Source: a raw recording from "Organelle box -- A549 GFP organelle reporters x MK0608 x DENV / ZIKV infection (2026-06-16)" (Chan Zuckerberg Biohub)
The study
Live A549 human lung adenocarcinoma cells, each well with one GFP organelle marker and one mCherry virus reporter, are imaged with or without dengue or Zika infection, in MK-0608 (an inhibitor of viral genome replication) or DMSO vehicle.

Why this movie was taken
It is one field of well D5 (Zika virus plus MK-0608, 30 uM), one of 16 for this condition with this marker; fields may overlap and are not independent replicates. Companion wells are Zika with DMSO, and uninfected with DMSO or MK-0608. Top left: GFP-TOMM20 (mitochondrial outer membrane). Top right: label-free phase, one plane. Bottom left: mCherry pAL17, a Zika translocation sensor; from general knowledge, such sensors are anchored in the endoplasmic reticulum and move into the nucleus once cut by the viral protease. Bottom right: merge, GFP green, mCherry magenta. Four frames, at 0, 6, 12 and 18 h after the first; filming began a few hours after virus was added, dose not given. 0.353 µm per pixel. GFP is a maximum projection that may not span the cells' depth; gamma is 0.7, bright parts can saturate, and bleaching, drift and focus are uncorrected. Cells can move, divide or detach unseen between frames.

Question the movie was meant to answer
In Zika-exposed cells given MK-0608, do the sensor's location and the mitochondria change over 18 h, and if so, how?

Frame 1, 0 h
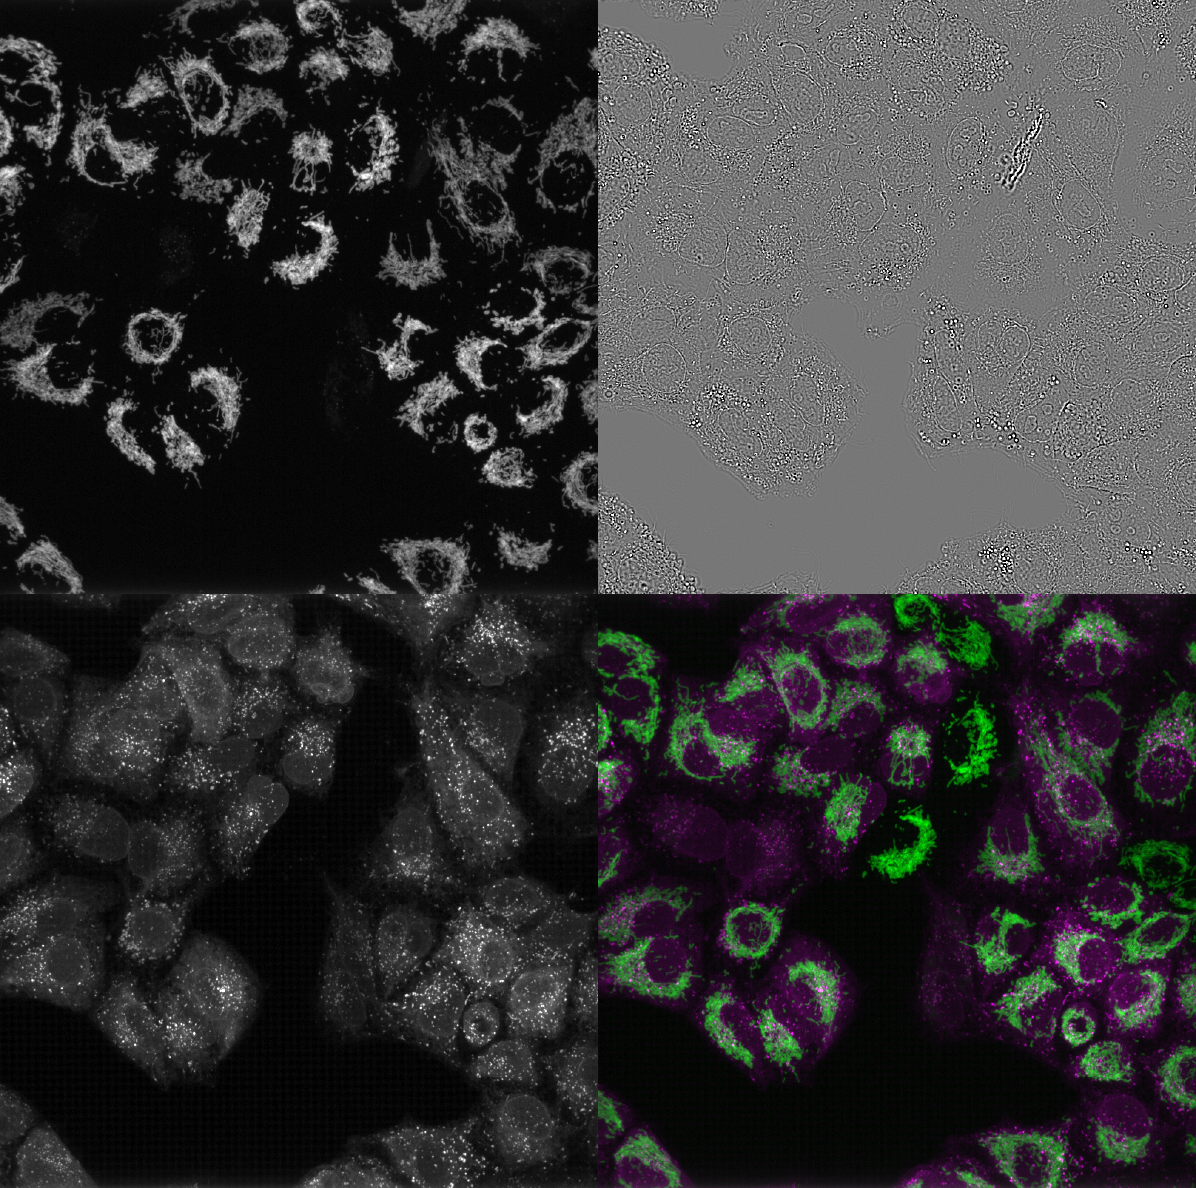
These A549 cells carry two readouts: TOMM20 marks the outer membrane of the mitochondria, and pAL17 should report Zika protease activity. Zika's RNA genome is translated at the ER into a polyprotein that the viral NS2B-NS3 protease helps to cut, and the same protease should free the ER-anchored sensor to enter the nucleus. MK-0608, a nucleoside analogue, should block the viral polymerase, leaving only incoming genomes to translate, probably too few to free much sensor. Mitochondria matter because they contact the ER where flaviviruses replicate, and other studies report that infection changes their fusion and fission.

At this first time point the cells look healthy: they are spread in patches with intact nuclei, and their mitochondria form dense, mostly tubular networks, gathered as rings or crescents around the nucleus with short pieces toward the periphery. The sensor is spread through the cell body with many bright puncta, perhaps aggregates or lysosomal mCherry. Several nuclei show a faint, even signal, but none stands out strongly, so there is no clear sign of protease activity; the faint signal could be uncut background or out-of-focus cytoplasm. Expression is mixed: a few cells with bright TOMM20 have almost no sensor and cannot report infection, while others carry sensor but little TOMM20.

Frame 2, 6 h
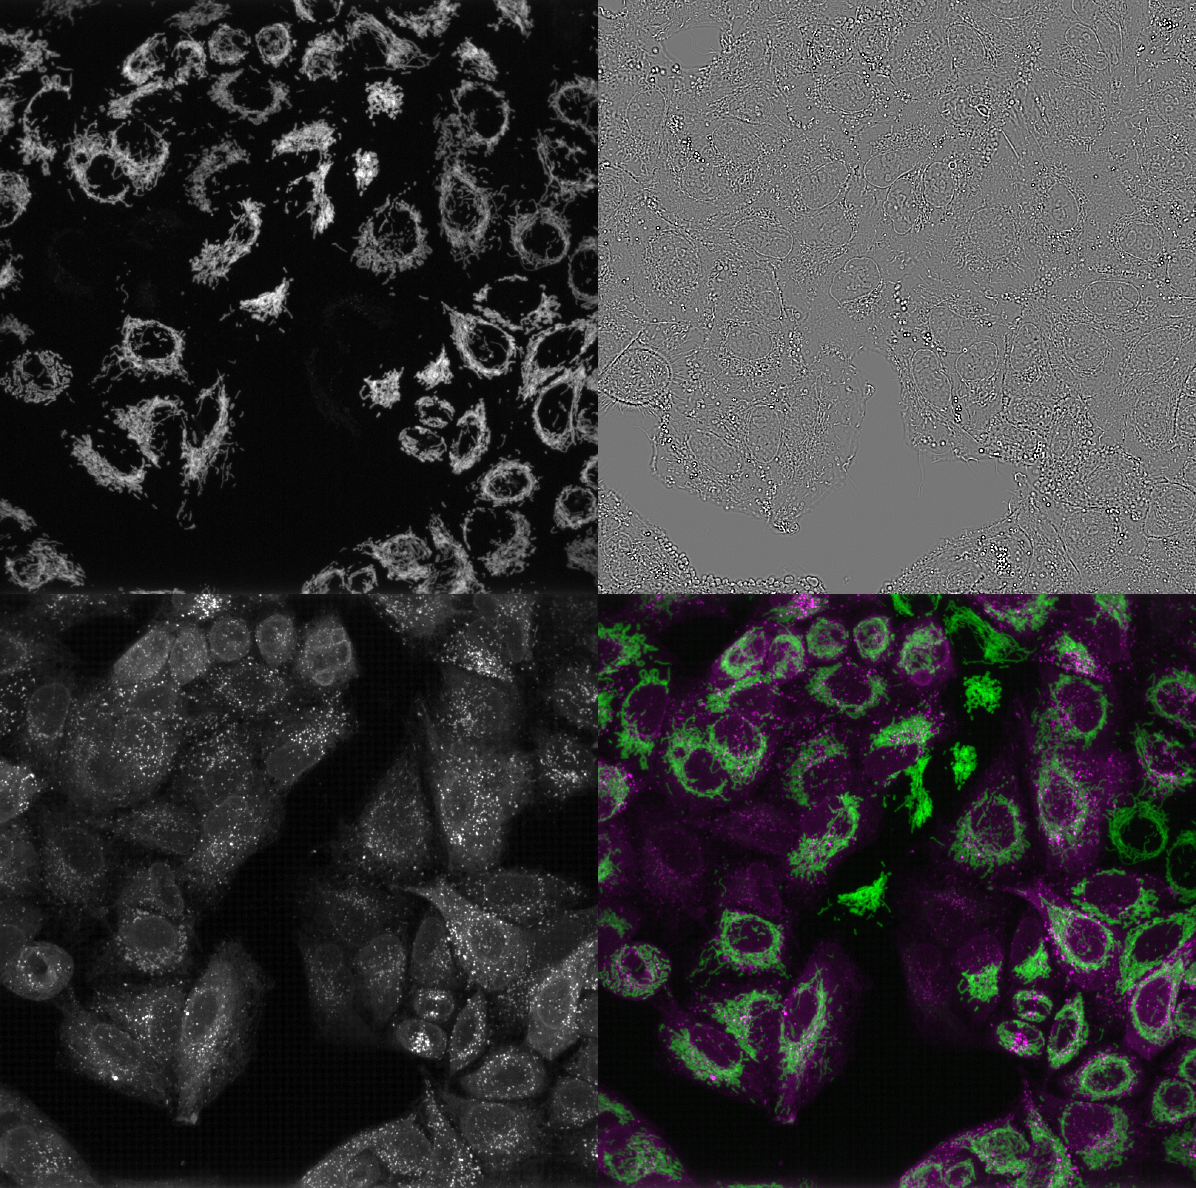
The cells keep growing and moving, with no convincing sign that Zika protease has become active. The sensor is still mostly cytoplasmic and punctate. A few small cells in the upper patch have evenly lit nuclei, but no brighter than some at 0 h, and cytoplasm above and below the nucleus in thick, compact cells could explain them. This says little about MK-0608, because Zika-exposed cells in vehicle show no clear relocation at this time either; it is probably too early for cut sensor to build up.

Mitochondria remain tubular, without general fragmentation. Their change from crescents to rings in some cells probably reflects movement and reshaping. One rounded cell at the left edge has short mitochondria around a small sensor-free centre, probably mitosis with chromosomes excluding the ER, though rounding before death is possible. In the right-hand patch a similar small rounded cell, with a tight mitochondrial ring and a sensor-free centre, was present at 0 h; a pair of small adjacent cells now lies close by, probably its daughters. Cells have spread into about a quarter of the open space, so the drug and any infection have not stopped division or motility.

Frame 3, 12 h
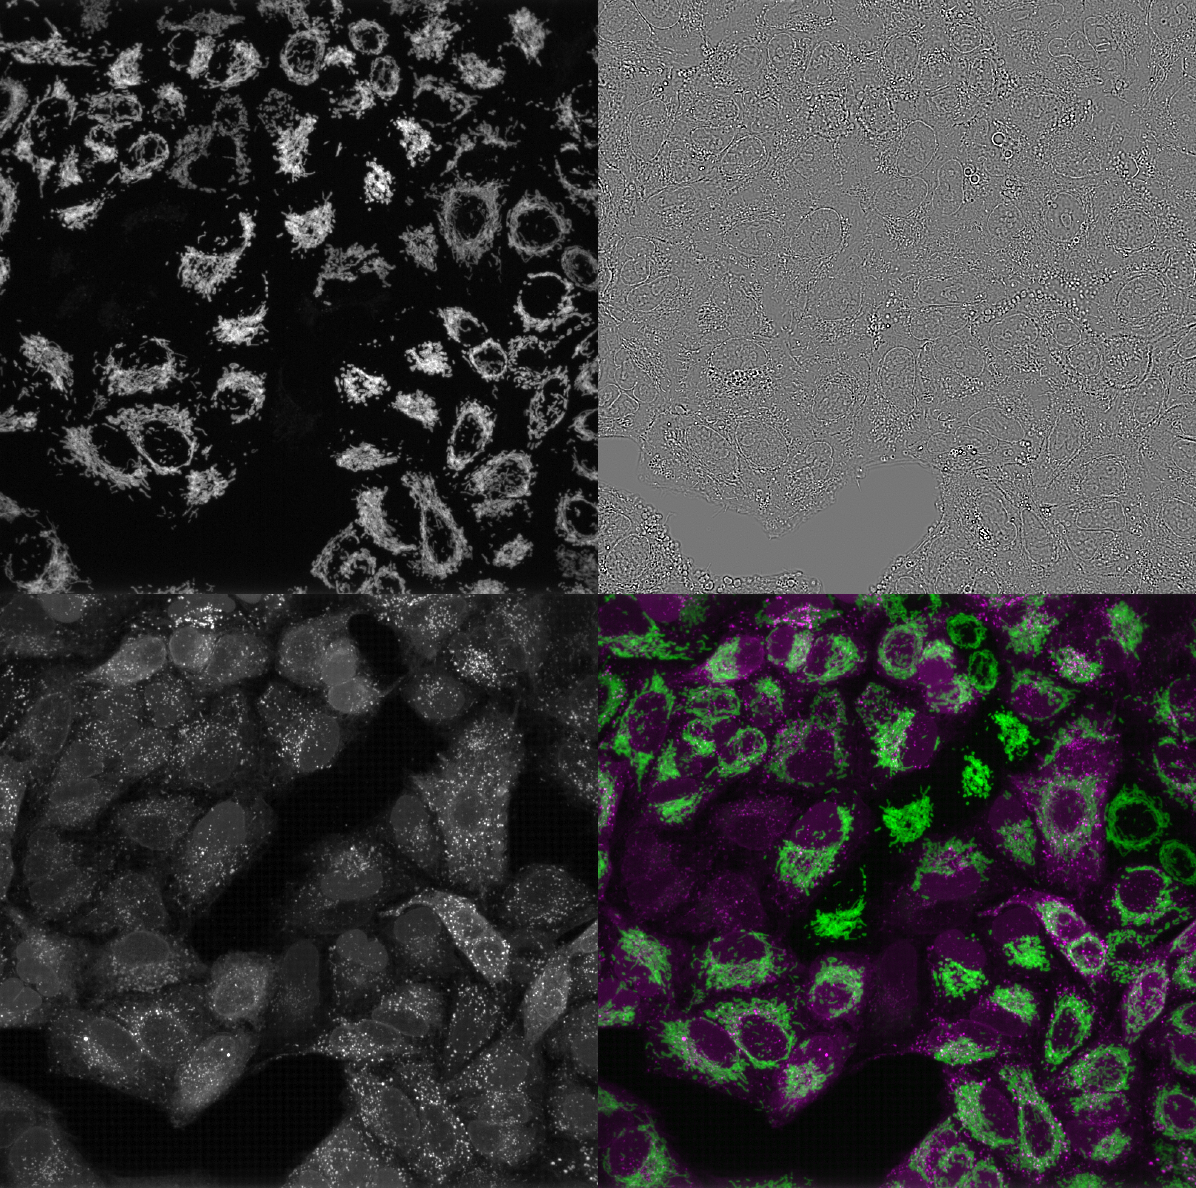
A few cells may now be sending a little sensor into the nucleus. In these, including one near the top and one beside a mitochondrial crescent in the middle of the field, the nucleus is smooth and slightly brighter than the surrounding cytoplasm. Across the field, however, nuclei are on average no brighter relative to their cytoplasm than in an uninfected MK-0608 field at the same time (about 1.4-fold in both), so any protease activity is still limited to a few cells, and free mCherry or cell thickness could explain some of them. In the vehicle-treated Zika wells many nuclei are already strongly lit at this time. MK-0608 has therefore probably delayed viral protein production, as expected of a polymerase inhibitor that slows genome copying. Most cells here keep punctate, cytoplasmic sensor.

Mitochondria remain largely tubular, but more cells pack them into a dense mass on one side of the nucleus, some with short, thick elements. Sensor-poor cells do this too, some already did at 6 h, and uninfected cells show the same one-sided masses, so this arrangement is ordinary for these cells and not a sign of infection by itself.

The rounded cell at the left edge is gone and two adjacent spread cells lie there, favouring mitosis over death, though the division itself was not seen. Cells have closed about a third of the remaining open space.

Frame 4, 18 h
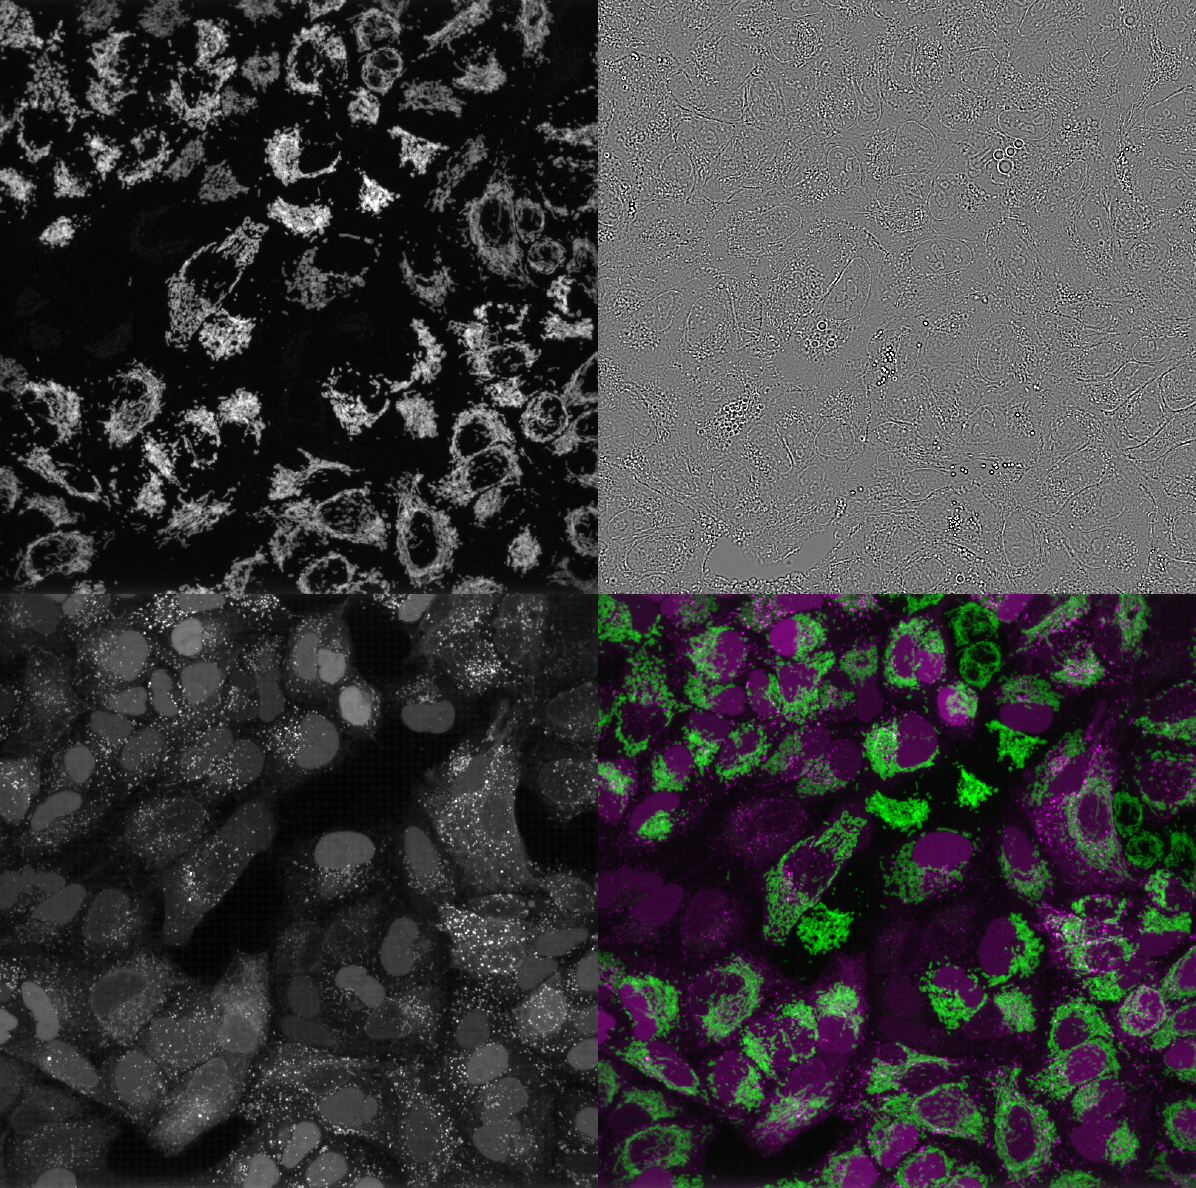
Many cells have now moved sensor into the nucleus, the clearest sign so far of Zika protease activity. Across the field, smooth nuclei stand out above their own cytoplasm, most of those measured at least twofold, which cell thickness would not explain. Uninfected cells, with or without MK-0608, keep the sensor cytoplasmic at the same time, so virus-independent cleavage is unlikely. The nuclei of vehicle-treated Zika cells were already bright 6 h earlier and are brighter now, so MK-0608 has probably delayed and weakened viral protein production without stopping it: replication may be partly escaping the drug, or cut sensor may be accumulating from incoming genomes. The effect varies within the well, since another field of it has fewer lit nuclei.

Mitochondria are shorter and rounder in some cells, some ring-like, often massed beside the nucleus. Several cells with sensor-filled nuclei show this, whereas the large cell at the right with cytoplasmic sensor keeps long tubules. The link is imperfect: sensor-poor cells also have short mitochondria, and some cells with lit nuclei stay tubular. Over the whole field fragmentation is only slightly above that at 0 h, whereas vehicle-treated Zika cells break their mitochondria up more clearly and uninfected cells hardly change. Infection-driven fission, held back by the drug, is therefore plausible but weakly supported here. Cells have nearly closed the lower gap, though a channel between the patches remains, without widespread death.

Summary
Zika's genome is translated at the ER, and the viral NS2B-NS3 protease should cut ER-anchored pAL17 so that mCherry reaches the nucleus; MK-0608 should block genome copying and so limit protease. At 0 h these A549 cells held the sensor mainly in the cytoplasm, with many puncta, and had mostly tubular TOMM20-marked mitochondria around the nucleus. At 6 h they had spread further, with no convincing relocation. At 12 h a few nuclei were slightly brighter than their cytoplasm, but the field as a whole did not differ from uninfected cells. By 18 h many nuclei across the field stood out smoothly, so cut sensor had probably accumulated, though some cells, such as the large one at the right, kept it cytoplasmic. Mitochondria were more often massed on one side of the nucleus from 12 h, and shorter or ring-like in some cells by 18 h. The cells nearly closed the lower gap, and rounded cells at 0 h and 6 h were each followed by an adjacent pair, so division probably continued; there was no widespread death.

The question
Largely answered for the sensor, weakly for the mitochondria. The sensor's location changes: it is mainly cytoplasmic at 0 and 6 h, doubtfully nuclear in a few cells at 12 h, and clearly nuclear in many at 18 h. One uninfected field with DMSO and one with MK-0608 showed no such change, so it probably reports viral protease. In two Zika fields with DMSO, many nuclei were already lit at 12 h and were brighter still at 18 h, so MK-0608 seems to delay and weaken protease activity without abolishing it. The compared fields come from one well per condition, and a second field of this well had fewer lit nuclei, so the size of the delay is uncertain. Mitochondria change little: one-sided masses occur in uninfected cells too, and shorter, rounder elements appear in some cells at 18 h, with field-wide fragmentation only slightly above that at 0 h. The Zika fields with DMSO became more fragmented and the uninfected fields did not. This fits infection-driven fission held back by the drug, but the link to sensor relocation in single cells is loose. Other studies report Zika-induced mitochondrial fragmentation in neural stem and glioblastoma cells (PMC7785723).

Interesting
1. Relocation appears in many scattered cells between 12 and 18 h, rather than spreading outward from a few. This could mean that one initial round of infection crossed the sensor's threshold at similar times, later than in vehicle because fewer genomes were copied. In Vero cells this inhibitor at 11 µM nearly abolished Zika antigen (PMC4862633), so relocation at 30 µM suggests a sensitive sensor or weaker drug action in A549 cells. Confidence is moderate for the pattern and low for the cause. Imaging every 30 minutes, measuring viral RNA alongside the sensor and blocking spread with neutralising antibody would test it.

2. Some sensor-filled nuclei at 18 h are bent or bean-shaped, including one in the lower middle of the field with mitochondria massed beside it. Zika builds a replication compartment next to the nucleus (PMC13517270), and in A549 cells its replication vesicles cluster on one side (PMC13288479), so the compartment might press on the nucleus. But lobed nuclei and one-sided mitochondria also occur here at 0 h and in uninfected cells, so ordinary A549 variation may be enough; confidence is low. Staining for NS3, double-stranded RNA and lamin, with nuclear shape measured against uninfected wells, would test it.

3. Bright puncta persist in many cells with sensor-filled nuclei, so part of the mCherry may be beyond the protease's reach, perhaps in lysosomes, where mCherry keeps its fluorescence (PMC3931630). Uninfected cells have similar puncta, so infection does not make them. Confidence is high that they persist and low on their identity. LAMP1 co-staining and an uncleavable sensor would test this.

